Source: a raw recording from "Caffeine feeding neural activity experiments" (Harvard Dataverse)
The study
Five starved, tethered female Drosophila were imaged in 4-min trials before, during and after drinking sucrose alone (one fly), or sucrose with 8 mg/ml (one) or 40 mg/ml caffeine (three). Pre-feeding trials and the sucrose-only fly are controls; trials of one fly are repeated measures.

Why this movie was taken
It is one whole post-feeding trial, not chosen for its content, starting 18.5 min after the start of the trial in which the fly was fed 40 mg/ml caffeine + 8 mg/ml sucrose. The fly is on an air-supported ball. Top left: two-photon cross-section of the cervical connective (axons between brain and nerve cord; paired giant fibres at the dorsal midline), dorsal up (inferred); pan-neuronal GCaMP6f green (calcium), tdTomato magenta (anatomy), not motion-corrected. Top right: motion-corrected GCaMP dF/F, black 0 or less, blue 40%, red 100%, orange 200%, yellow 300%, white 400% or more; F0 from this trial's dim frames; residual motion can mimic signal, mainly at edges. Bottom: side camera, head right. 243 frames, 0.986 s each, 0-239.5 s; each averages 16 scans, so moving legs or ball blur and steps are not resolved. 0.48 µm/px across, about 0.5 vertically (inferred); side-view scale unknown.

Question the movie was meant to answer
Does calcium activity in the connective change during this trial after caffeine feeding, where and when, and how does any change relate to the fly's visible behaviour?

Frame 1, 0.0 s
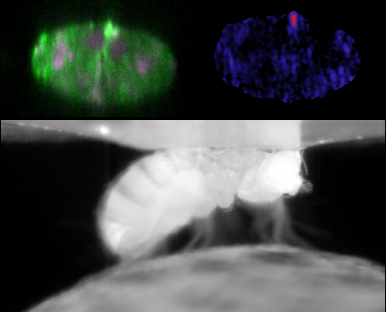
The cervical connective is the fly's narrow cable between brain and nerve cord. Descending axons carry commands down to the leg and wing circuits, and ascending axons report back on limb state and ongoing behaviour. The two large, round, GCaMP-poor profiles flanking the dorsal midline are the giant fibres, known from other work to drive escape take-off. GCaMP6f brightens when spikes let calcium into an axon, while tdTomato marks structure.

Drunk caffeine should reach the nervous system through the gut and haemolymph. Its known targets include phosphodiesterases, whose block raises cAMP, ryanodine receptors that release stored calcium, and adenosine receptors. In flies its wake-promoting effect needs dopamine but not the one known adenosine receptor (PMC4751479). The trial asks whether, 18.5 min after the feeding trial began, this changes traffic in the cable, and whether behaviour changes with it.

At the start, most axons sit near baseline, with only weak, patchy dF/F. One small site at the dorsal midline, between and just above the giant fibres, is clearly active at about 100%, though it lies at the tissue edge, where residual motion could contribute. The giant fibres themselves stay dark. The legs are smeared within this one-second average, so the fly is moving them, probably walking. A single frame cannot tie this activity to caffeine.

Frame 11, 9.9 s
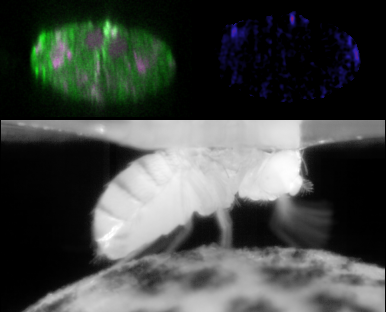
The fly switches from moving its legs over the ball to standing and working its forelegs. By 9.9 s the ball and the other legs are fairly sharp while the forelegs sweep a fan beneath and ahead of the head, probably foreleg rubbing or another grooming movement.

Axons near both lateral margins are up from 1.0 s and reach about 100% in spots by 2-3 s, while the connective is displaced; tdTomato rises there too, so part of this is motion. They return only weakly with the 9.9 s sweep, and in recordings of descending neurons the grooming axons lie mainly ventrally (PMC9605690), so a grooming command here is only a guess.

The strongest event is different. At 4.0 s, as the fly curls its abdomen with its forelegs planted, a second dorsal-midline site fires to about 240%, a few micrometres across the midline from the one active at the start, together with one spot at a single lateral edge. It halves by 4.9 s and decays over about 2 s. GCaMP6f more than doubles at this midline site with little change in tdTomato, so this is real calcium.

Most of the cable is quiet at 7.9 s although legs and ball are blurred, so leg movement alone does not light it broadly. The giant fibres stay dark. These are brief, local signals, with no sustained, caffeine-like rise yet.

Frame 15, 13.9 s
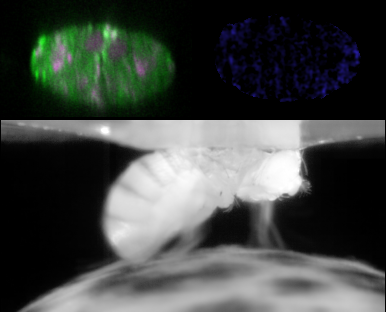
The fly breaks off its foreleg sweeping and shifts into whole-body movement. Its forelegs are still sweeping at 10.9 s over a nearly still ball. More legs join in at 11.9 s, and by 12.9 s the legs and ball are smeared. At 13.9 s the abdomen is drawn forward and curled under, with the hind legs and ball still blurred. This could be pushing or walking, or hind-leg work near the abdomen.

The second dorsal-midline site, the one that fired at 4.0 s, flares above 100% at 11.9 s with the same single lateral-edge spot, while its neighbour across the midline stays weak. The repeat suggests that these two sites share a drive. Descending command or ascending feedback could produce it, but the first burst came with planted forelegs and this one at the end of a sweep, so no single action explains both. The scattered spots at 12.9 s are less secure, because the connective itself shifts and blurs then.

Dorsolateral signal had faded at 10.9 s despite continued sweeping, which argues against a simple foreleg readout. By 13.9 s the cable is near baseline although movement continues, with no sustained rise and dark giant fibres.

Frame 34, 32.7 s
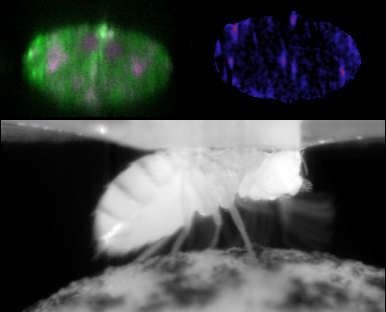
The fly alternates vigorous leg movement over the ball with a brief slower phase, then returns to standing foreleg sweeping. At 16.8 s the abdomen is tightly curled, the forelegs are planted and the hind legs work near its tip, perhaps hind-leg grooming; the cable is nearly silent. Legs and ball blur repeatedly from 18.8 to 29.7 s, probably walking or pushing, with a short foreleg sweep at 24.7 s. By 32.7 s the abdomen is extended, the other legs are planted and the forelegs sweep ahead of the head.

The first dorsal-midline site, active at the start, is up at 19.8, 26.7 and 29.7 s, but weak at 23.8 s despite movement, so it is not a simple readout of leg motion. Its neighbour, which fired at 4.0 and 11.9 s, stays silent throughout, so the two sites carry different signals.

Marginal spots on both sides brighten at 26.7 s, fade by 29.7 s and return at 32.7 s with spots near the midline. At 26.7 s tdTomato at the dorsolateral site rises at least as much as GCaMP6f while the connective is displaced, so that rise is probably tissue motion; the connective is displaced again at 32.7 s. The giant fibres stay dark, and no sustained rise appears.

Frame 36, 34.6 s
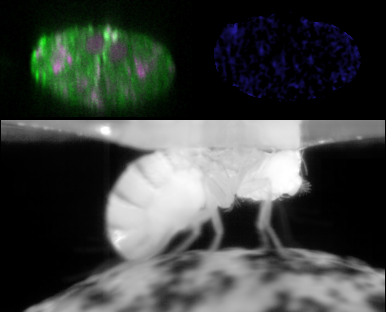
The fly ends its foreleg bout in about a second and returns to the curled posture seen at 16.8 s. At 33.6 s one average holds both states: a fading foreleg fan alongside planted forelegs, a smeared ball and a doubled abdomen edge. By 34.6 s the forelegs stand on the ball, and the abdomen is curled under with the hind legs reaching back beneath it, perhaps hind-leg grooming again.

Axons near the lateral margins stay active through the switch, at about 100% in spots at 33.6 s, while the dorsal-midline site is already weaker. By 34.6 s both have fallen to near baseline. GCaMP6f decays fast enough for this to reflect axons ceasing to fire as foreleg work stops.

The connective also moves sideways and sharpens as the abdomen curls, but tdTomato at the dorsolateral site barely changes at 33.6 s while GCaMP6f rises by about a third. That favours real calcium in these axons at the end of the sweep, with motion a weaker rival here. This second near-silent curled phase argues against a sustained rise so far; the giant fibres remain dark.

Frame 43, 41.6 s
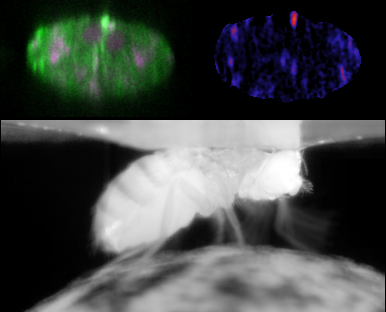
The fly leaves its curled posture for a new foreleg bout, and some axons begin to brighten before that bout is established. From 34.6 to 37.6 s the cable stays near-silent while the abdomen is curled, although the legs shift and blur on the ball, so leg movement alone again fails to drive it. The first dorsal-midline site is weakly up from 38.6 s, and at 40.6 s faint lateral and central spots join it as leg blur increases. By 41.6 s the abdomen has extended, the forelegs sweep ahead of the head, this midline site exceeds 100% and lateral spots are weaker.

The connective slides dorsally by about 5 µm between 34.6 and 40.6 s, with the abdomen still curled. Most of the cable stays dark through this slide, so a smooth displacement of this size does not by itself create broad dF/F. The early midline rise could be descending drive preparing the switch, feedback from the increasing leg movement, or a small edge effect of the slide. The 41.6 s peak is also less secure because the connective has shifted sideways and softened. The giant fibres remain dark, and the quiet before this points to bouts rather than a sustained rise.

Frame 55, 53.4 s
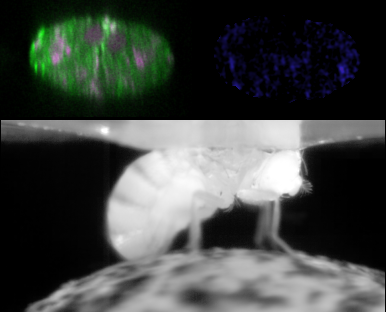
The fly makes two foreleg bouts separated by whole-leg movement, then curls its abdomen again, and two neighbouring dorsal-midline sites take turns. The first had peaked as the initial bout began at 41.6 s and is weaker by 42.6 s. The second then fires during steady sweeping, to about 160% at 43.5 s and 220% at 44.5 s, with the same single lateral-edge spot that accompanied it at 4.0 and 11.9 s. By 45.5 s it has fallen below 100% and the lateral axons are near baseline, although sweeping continues over a still ball. This steady posture and a doubling of GCaMP6f with little change in tdTomato make the burst secure.

Legs and ball blur at 46.5-47.5 s. When sweeping resumes at 48.5 s, both midline sites stay nearly silent and only small lateral spots return. The abdomen is similarly extended in both bouts, so neither sweeping nor posture alone triggers the burst.

A last whole-leg movement at 52.5 s brings weak marginal and central spots with the connective displaced, so motion may contribute. By 53.4 s the forelegs are planted and the cable is near baseline, another quiet curled phase, with dark giant fibres. Because F0 comes from this trial, a steady caffeine-raised baseline would be hidden.

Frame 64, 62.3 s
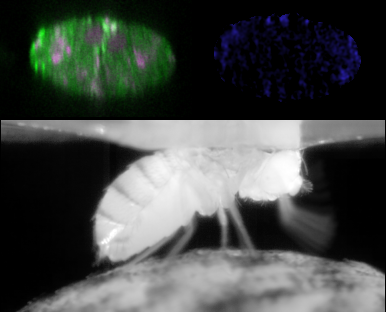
The fly stays curled until about 60.4 s, probably with its hind legs working near the abdomen tip, then extends its abdomen and resumes foreleg sweeping. Two dorsal-midline sites fire separately beforehand. The first rises alone to nearly 100% at 56.4 s, with a faint foreleg smear and hind-leg blur, and is weak a second later. The second rises at 58.4 s, peaks near 250% at 59.4 s with the forelegs still planted, and is down to about 110% at 60.4 s, when the forelegs begin to move. Its usual partner, one lateral-edge spot, rises with it. By 61.4 s, as the posture changes, the midline is weak and a faint rise spreads across the cable; by 62.3 s the sweep is established and that has mostly faded.

Curled phases are therefore not always quiet. The stable posture, and GCaMP6f that more than doubles with a much smaller change in tdTomato, mark the second burst as real calcium. It leads this foreleg bout by about 2 s, which fits preparation or arousal, but it also came in mid-sweep at 44.5 s, so it has no fixed place in the bout. The 56.4 s flare ended without one. Weak lateral signal during sweeping again undercuts a simple foreleg readout. The giant fibres stay dark, and no sustained rise appears.

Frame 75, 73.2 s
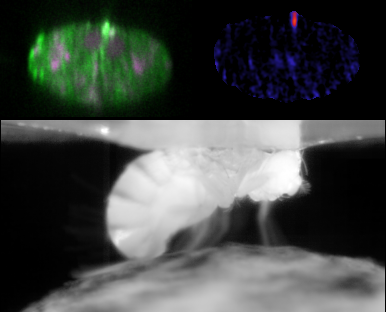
The fly turns a foreleg bout into whole-leg movement, and marginal and dorsal-midline signals rise at different moments. Marginal sites stay mostly weak during sweeping at 62.3-64.3 s. They rise at 66.3 s as the other legs and ball begin to blur, and peak at about 100% in spots at both margins at 67.3-68.3 s, while the abdomen is blurred but still fairly extended. By 69.3 s the abdomen is curling and they have faded, and at 71.3 s the cable is nearly silent despite continued leg and ball movement.

This could be activity at a change of action, but the tissue is displaced at the peak and tdTomato at the brightest dorsolateral site rises as much as GCaMP6f, so that spot is probably motion. The ventrolateral spot on the other side brightens without tdTomato and is more likely to be calcium.

At 73.2 s the first dorsal-midline site alone exceeds 100%, also bright in raw GCaMP6f, while the abdomen stays curled. Faint streaks behind it suggest a hind leg swinging backward, but similar streaks at 71.3 s came without this flare. The giant fibres remain dark, and the 71.3 s silence again argues against a sustained rise within the trial.

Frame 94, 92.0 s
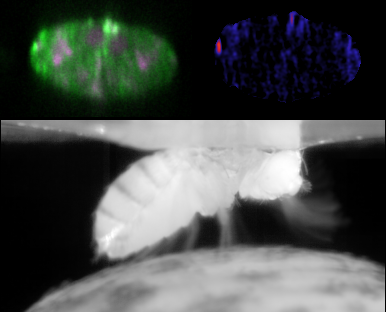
The fly makes several brief bouts of vigorous whole-leg movement between quiet curled phases, and the dorsal-midline axons tend to fire before or at the start of them. The first midline site peaks near 170% at 74.2 s, with hind-leg streaks behind a still fairly curled abdomen, two seconds before the legs smear fully at 76.2 s. At 82.1 s, with the fly still curled, the second site fires to about 190% with its single lateral-edge partner; a second later the legs blur and the first site takes over at about 130%.

At 76.2 and 83.1 s spots also appear near both lateral margins and in the centre below the giant fibres. The connective is displaced then, and tdTomato rises at the dorsolateral site as much as GCaMP6f and partly at the centre, so much of this repeated pattern is probably tissue motion. It returns more weakly in a third leg bout at 88.1 s.

The cable is nearly silent at 79.2 s although legs and ball still move, and again at 86.1 and 89.1 s. Ball movement alone still does not drive these axons.

By 92.0 s the abdomen is extended and the forelegs sweep, with one lateral-edge spot at about 100%, on the side opposite the earlier partner spot. The giant fibres stay dark, and the repeated returns to near baseline argue against a sustained rise within the trial.

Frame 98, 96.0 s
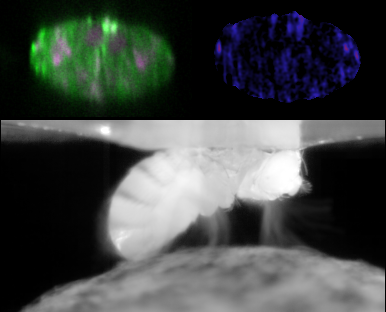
The fly passes from foreleg sweeping into mixed movement of all its legs, then curls its abdomen, and this time the dorsal-midline axons do not flare. From 93.0 s the other legs and ball blur while the forelegs still sweep; by 94.0-95.0 s foreleg contact with the ball and sweeping share the same averages. The abdomen curls slightly at 94.0 s, re-extends, then curls clearly at 96.0 s.

The midline site stays well below 100% in this interval, so a change of action does not require strong activity there. That weakens its proposed role as a general switch or preparation signal.

Axons at one lateral margin stay near 100% at 92.0-93.0 s, then fade at 94.0-95.0 s as sweeping gives way. Their one-sidedness might reflect asymmetric drive or feedback, but edge motion remains possible. The faint, scattered rise at 95.0-96.0 s, with weak spots at both margins, accompanies body movement and is no more secure. The giant fibres stay dark.

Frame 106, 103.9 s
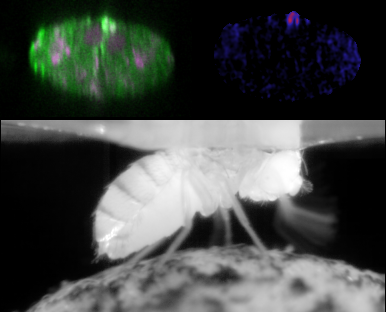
The fly leaves a curled, leg-moving phase for a new foreleg bout, and the dorsal-midline axons fire strongly just before it. From 98.0 to 100.9 s the cable is nearly silent while the abdomen stays curled and the legs and ball move, so ongoing leg movement again recruits little here. At 101.9 s, with the abdomen still curled, the forelegs planted and only a faint foreleg smear, both midline sites jump together to about 170-190%, and the second site's partner at one lateral edge reaches nearly 300%. The rest of the cable stays dark and the connective is hardly displaced. GCaMP6f doubles at the second site and the edge with a smaller change in tdTomato, so this is real calcium.

By 102.9 s the abdomen has extended and a foreleg sweeps. The second site and edge spot are already weak, while the first site holds near 145% and falls to about 75% at 103.9 s as sweeping continues over a stable ball. The onset about a second ahead of the posture change fits descending drive or an arousal change better than feedback from the sweep, though the legs were not still. The weak response around 93-96 s shows that it is not obligatory. The giant fibres stay dark, with no sustained rise.

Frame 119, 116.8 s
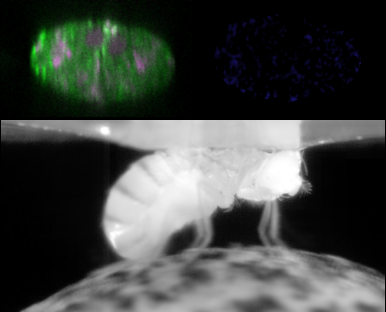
The fly makes two foreleg bouts, each ending in vigorous whole-leg movement, then curls its abdomen, and the dorsal-midline and lateral axons separate clearly. The midline has nearly faded by 105.9 s despite continued sweeping. One second into the next bout, at 109.9 s, the second midline site fires to about 180% with its single lateral-edge partner, and is down to about 85% at 110.8 s with the margins weak. By 112.8 s the pattern has changed: both margins reach about 70-80% in spots while the midline is weak, although the forelegs still sweep. These sites therefore probably carry different signals, not one shared arousal level.

The lateral rise at 112.8 s comes with the connective fairly sharp, the ball still and no change in tdTomato at the dorsolateral site, which favours real calcium there; descending drive or early posture feedback could explain it. At 107.9 and 114.8 s, marginal and central spots accompany leg blur and displaced, softened tissue, as at 76.2 and 83.1 s. At 114.8 s tdTomato rises as much as GCaMP6f at the dorsolateral site, so motion probably explains that spot.

By 116.8 s the curled fly's cable is nearly silent although the ball is moving. The giant fibres stay dark, with no sustained rise.

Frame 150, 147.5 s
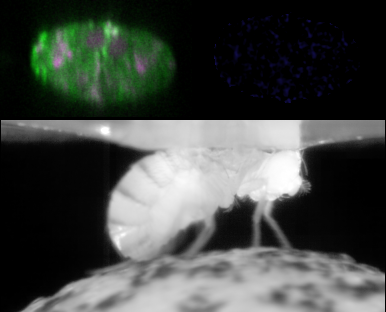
The fly spends most of this half-minute curled, but breaks off for a short foreleg bout and fires its strongest midline burst of the trial so far. From 117.8 to 121.7 s the cable is near silent while the legs shift on the ball. At 122.7-124.7 s the abdomen loosens and the forelegs sweep ahead of the head; the first midline site reaches about 70% and marginal spots rise weakly, with the connective displaced. By 126.7 s the hind legs smear near the abdomen tip with little signal. Further leg bouts at 130.6 and 134.6 s bring brief marginal spots, and the first midline site to about 90% at 134.6 s.

At 140.5 s, with the abdomen curled, the forelegs planted and the connective sharp, the second midline site jumps to about 400%, the first to about 140% and the lateral-edge partner to nearly 300%. The second site falls to about 240% at 141.5 s and 135% at 142.5 s. GCaMP6f triples there against a much smaller tdTomato change, so this is real calcium. The legs smear at 141.5 s and fully at 143.5 s, so the burst leads vigorous movement by one to three seconds, as descending drive or arousal might; its decay is probably partly indicator.

By 147.5 s the fly is nearly still and the cable silent. The giant fibres stay dark, with no sustained rise.

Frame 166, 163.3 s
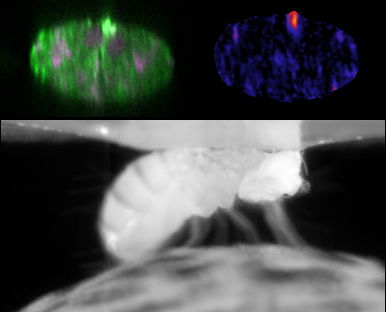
The fly breaks its curled pause with bursts of leg movement, and the first dorsal-midline site fires around two of them. A burst at 148.5 s smears the legs and abdomen, and the midline rises with it, to just over 100% at 149.4 and 150.4 s, by when the abdomen is curled again, the forelegs are planted and only the hind legs blur. At 152.4 s all visible legs smear and the abdomen shifts, yet the midline is silent and only a faint rise spreads through the cable. More movement therefore does not mean more midline activity; these axons may carry drive or feedback for a particular action, or an arousal change.

The cable then returns to near silence, and at 158.3-160.3 s the ball is almost still. From 161.3 s the abdomen swings and the legs and ball blur, and the midline climbs over 3 s to about 160%, brightest at 163.3 s, with small marginal spots and a weak wider rise. Raw GCaMP6f brightens by a quarter to 40% at the midline in both flares with a smaller tdTomato change, and the connective is sharp at both peaks, favouring real calcium. The second site stays silent. Faint streaks behind the abdomen accompany both flares, as at 73.2 s, perhaps hind-leg swings. The giant fibres stay dark, with no sustained rise.

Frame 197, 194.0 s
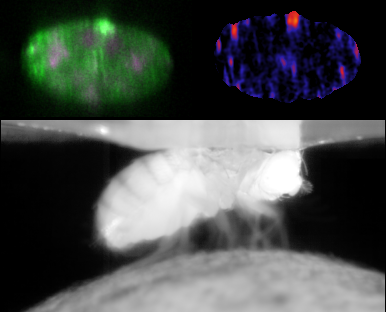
The fly makes three short foreleg bouts between curled phases, then enters vigorous whole-leg movement, and the first dorsal-midline site grows active over the last ten seconds. In the first bout, at 168.2-169.2 s, both lateral margins reach about 90-100% in spots while the midline is weak; at 169.2 s tdTomato changes little, favouring calcium. The fly curls with its forelegs planted and a quiet cable at 170.2-171.2 s, sweeps again at 172.2-173.2 s with one lateral-edge spot at about 100%, and sweeps once more at 179.1 s with only weak signal. Foreleg work therefore has no fixed signature here.

The midline rises briefly to about 85% at 183.1 and 185.1 s, then stays up from 186.1 s and climbs to about 145% at 189.0 s, mostly with the abdomen curled. A rounded structure hangs beneath the head from 171.2 s, behind planted forelegs, probably a partly extended proboscis. It is out at 187.0-191.0 s with midline activity but also at 171.2 and 177.2 s without it.

At 193.0 s the abdomen extends, legs and ball smear, and both midline sites, the lateral-edge partner and marginal and central spots rise together. The midline, edge and one dorsolateral site brighten in GCaMP6f with little change in tdTomato, so these are fairly secure. By 194.0 s the tissue is more displaced and the other spots are not. The giant fibres stay dark, with no sustained rise.

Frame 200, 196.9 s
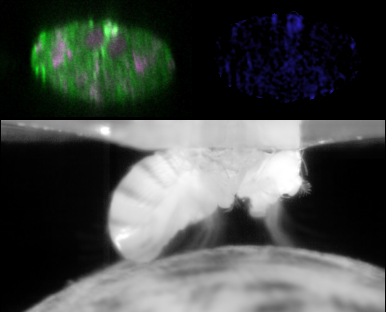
The fly pulls out of its vigorous whole-leg bout by curling its abdomen, and the active axons wind down in sequence rather than all together. Within a second, by 195.0 s, the abdomen is tucked and the connective has sharpened and shifted back. Most marginal and central spots vanish with that shift, so they could have been either brief activity or displaced tissue.

The first dorsal-midline site stays near 120% at 195.0 s, falls to about 80% at 196.0 s and is weak by 196.9 s; the second site has already stopped. One dorsolateral site also outlasts the posture change at about 100%, with tdTomato near its usual level, then fades by 196.0 s, which favours real calcium there too. The midline decline, spread over about 3 s, is probably slower than GCaMP6f decay alone, suggesting that firing tapers off.

The legs and ball still blur at 196.9 s, so movement outlasts this signal. A rounded structure is lowered beneath the head, probably the proboscis, without a flare. The giant fibres stay dark, and the cable again returns to near baseline.

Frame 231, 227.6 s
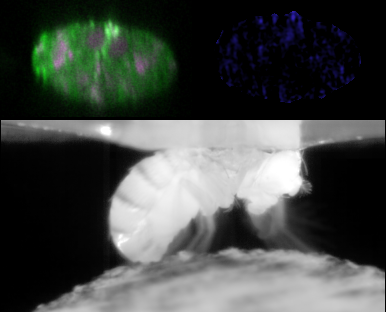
The fly makes two short foreleg bouts and then settles into its quietest curled phase, and the connective falls almost silent with it. A whole-leg bout at 198.9-199.9 s brings only weak spots, and the cable is near silent at 201-204 s. At 204.9 s the forelegs sweep ahead of the head, and as the legs smear and the abdomen shifts at 205.9-206.8 s one lateral-edge spot reaches about 90-100% with tdTomato unchanged. At 207.8 s, with the fly curled again, small spots at and beside the dorsal midline rise for a moment, fading within about a second. This could be brief drive or feedback around the end of the bout.

From 212.8 to 214.8 s the abdomen extends and the forelegs sweep again, yet only faint signal appears, and the leg bout that follows adds little. Foreleg work alone again recruits few of these axons.

From about 218 to 227 s the fly stays curled with low-level leg movement and the cable is at its quietest. A rounded structure hangs beneath the head at 201.9, 211.8 and 225.6 s, behind both planted forelegs, so it is probably the proboscis; it comes without a flare. The second midline site is silent throughout. The giant fibres stay dark, with no sustained rise.

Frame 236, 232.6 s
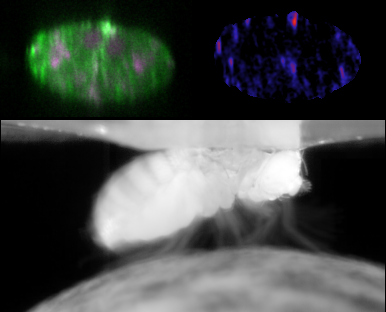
The fly ends its mostly quiet curled phase with two quick surges of whole-leg movement around a foreleg sweep, and the dorsal-midline axons rejoin. At 228.6 s the abdomen is still partly curled, with the forelegs starting to smear and the cable near baseline. By 229.6 s the abdomen has extended and the legs and ball smear, probably walking or pushing. At 230.6 s the forelegs sweep a broad fan ahead of the head. The abdomen partly re-curls by 231.6 s, then extends again at 232.6 s.

Midline, marginal and central spots appear in both surges, but the marginal and central ones weaken between them as the connective sharpens and returns. tdTomato at the dorsolateral site rises more than GCaMP6f in both surges, so motion probably explains that spot. At 230.6 s the midline keeps two adjacent spots near 100%, but raw GCaMP6f is only slightly brighter there, so brief firing is possible rather than secure; it weakens by 231.6 s. The second site, source of the large earlier bursts, stays silent.

The rounded structure beneath the head is hidden in the leg smear during each surge. With both forelegs planted in front of it just before, it is probably the proboscis. The giant fibres stay dark, with no sustained rise.

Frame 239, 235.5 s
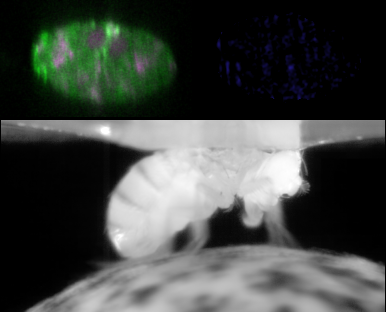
The fly ends its second surge by curling its abdomen within about a second, and the dorsal-midline axons fall quiet almost as quickly. From about 100% at 232.6 s, the midline site is weak by 233.6 s, faint at 234.6 s and near baseline by 235.5 s. After the 194.0 s bout it stayed above 100% once the abdomen had curled; this faster fall needs little continued firing, since GCaMP6f decay could account for much of it.

Marginal and central spots vanish as the connective sharpens and shifts back, so tissue motion remains a strong rival there. The ball nearly stops at 234.6 s, then legs and ball move again at 235.5 s without recruiting the cable.

The paired midline spots are still bright in raw GCaMP6f when dF/F is silent, so these axons are simply bright at rest, and only a change in them reports firing. The giant fibres stay dark. Late in the trial, activity still returns to near baseline, with no sustained rise.

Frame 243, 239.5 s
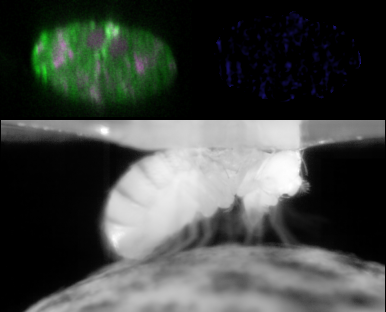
The first dorsal-midline site fires one last isolated burst while the fly stays curled. It rises faintly at 236.5 s, peaks near 150-200% at 237.5 s, falls to about 60% at 238.5 s and reaches baseline by 239.5 s. Raw GCaMP6f brightens there at the peak, tdTomato does not and the connective barely shifts, favouring real calcium despite a slight tightening of the abdomen.

Streaks behind the abdomen at 236.5 s, probably hind-leg swings, precede the peak, as around 73-74 s. A hind-leg link, whether drive or feedback, remains possible but loose, since such streaks also came without a flare. By 239.5 s the legs and ball blur and a foreleg smear appears ahead of the head, yet the cable is silent. The flare could also be preparatory. The rounded structure hangs beneath the head at 236.5-237.5 s with the forelegs planted beside it, so it is probably the proboscis; by 239.5 s moving legs obscure it.

Across the trial, activity came as brief, local bursts loosely tied to behaviour, with no sustained rise and dark giant fibres. A caffeine effect needs comparison with pre-feeding trials and the sucrose-only fly.

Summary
The cervical connective carries descending commands and ascending feedback between brain and nerve cord, and GCaMP6f reports calcium entering its axons as they fire. The fly alternated among short foreleg bouts (probably grooming), whole-leg movement (probably walking or pushing) and curled-abdomen phases, some perhaps including hind-leg grooming. From about 171 s its proboscis was probably often partly extended.

Two neighbouring dorsal-midline sites, a few micrometres apart, gave the most secure signals, because tdTomato changed little with them. The first rose often, peaking at about 110-170% at 74.2, 101.9, 150.4, 163.3, 189.0, 193.0 and 237.5 s. The second fired in ten discrete bursts, each with one spot at a single lateral edge: at 4.0, 11.9, 44.5, 59.4, 82.1, 101.9, 109.9, 140.5 (about 400%), 187.0 (weak) and 193.0 s, and not again. Bursts led a change of action at 59.4, 82.1, 101.9 and 140.5 s, but at 44.5 and 109.9 s the fly was already sweeping. Lateral axons rose separately at 33.6, 112.8 and 169.2 s. Widespread spots at 26.7, 76.2, 83.1 and 229.6 s came with tissue displacement and matching tdTomato rises at the dorsolateral site, and are probably partly motion. All groups could stay quiet while the legs moved. The giant fibres showed no burst and no escape was seen. The cable was quietest at 158-160 and 218-227 s.

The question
Partly. Calcium did change within the trial, in brief bursts mainly at the dorsal midline and lateral margins, loosely tied to behaviour. The second midline site is silent at 100.9 s and bursts at 101.9 s before a foreleg bout; it bursts again at 140.5 s before leg movement; the first is silent at 239.5 s while the legs move. Timing at about one second cannot separate command from feedback. No sustained rise or slow wave was seen: dF/F averaged over the cable never passed about 17%, whereas another fly 37 min after starting the same drink rose to about 165%. F0 from this trial would still hide a steady baseline shift. Brief whole-cable rises (peaks about 25 and 55%) also occur in unfed trials of two other flies, so bursts as such need no caffeine. Whether caffeine altered them is unanswered: that needs this fly's pre-feeding trials and more than one sucrose-only fly.

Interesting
1. The second midline site and one lateral-edge site fired together, ten times, with no single behaviour and none in the last 46 s. They may be branches of one drive or two axons sharing input. Confidence in calcium is high, in the meaning low. Test: faster imaging with sparse lines for dorsal-midline neurons, and the burst rate in this fly before feeding.

2. The first midline site may relate to hind-leg swings: streaks behind the abdomen came with or just before 7 of its 13 largest peaks, against about 31% of moments by chance. Confidence is low. In other recordings many dorsal descending axons encode walking (PMC9605690), so drive, feedback and arousal all remain open. Test: leg tracking from several cameras, with silencing.

3. The connective shifted with abdominal posture (33.6-34.6, 194.0-195.0 s), perhaps through mechanical coupling or haemolymph pressure. It also slid about 5 µm dorsally at 34.6-40.6 s in one curled phase. Confidence in the association is moderate, in the mechanism low. Test: passively move the abdomen in flies expressing calcium-insensitive GFP and measure tissue displacement.

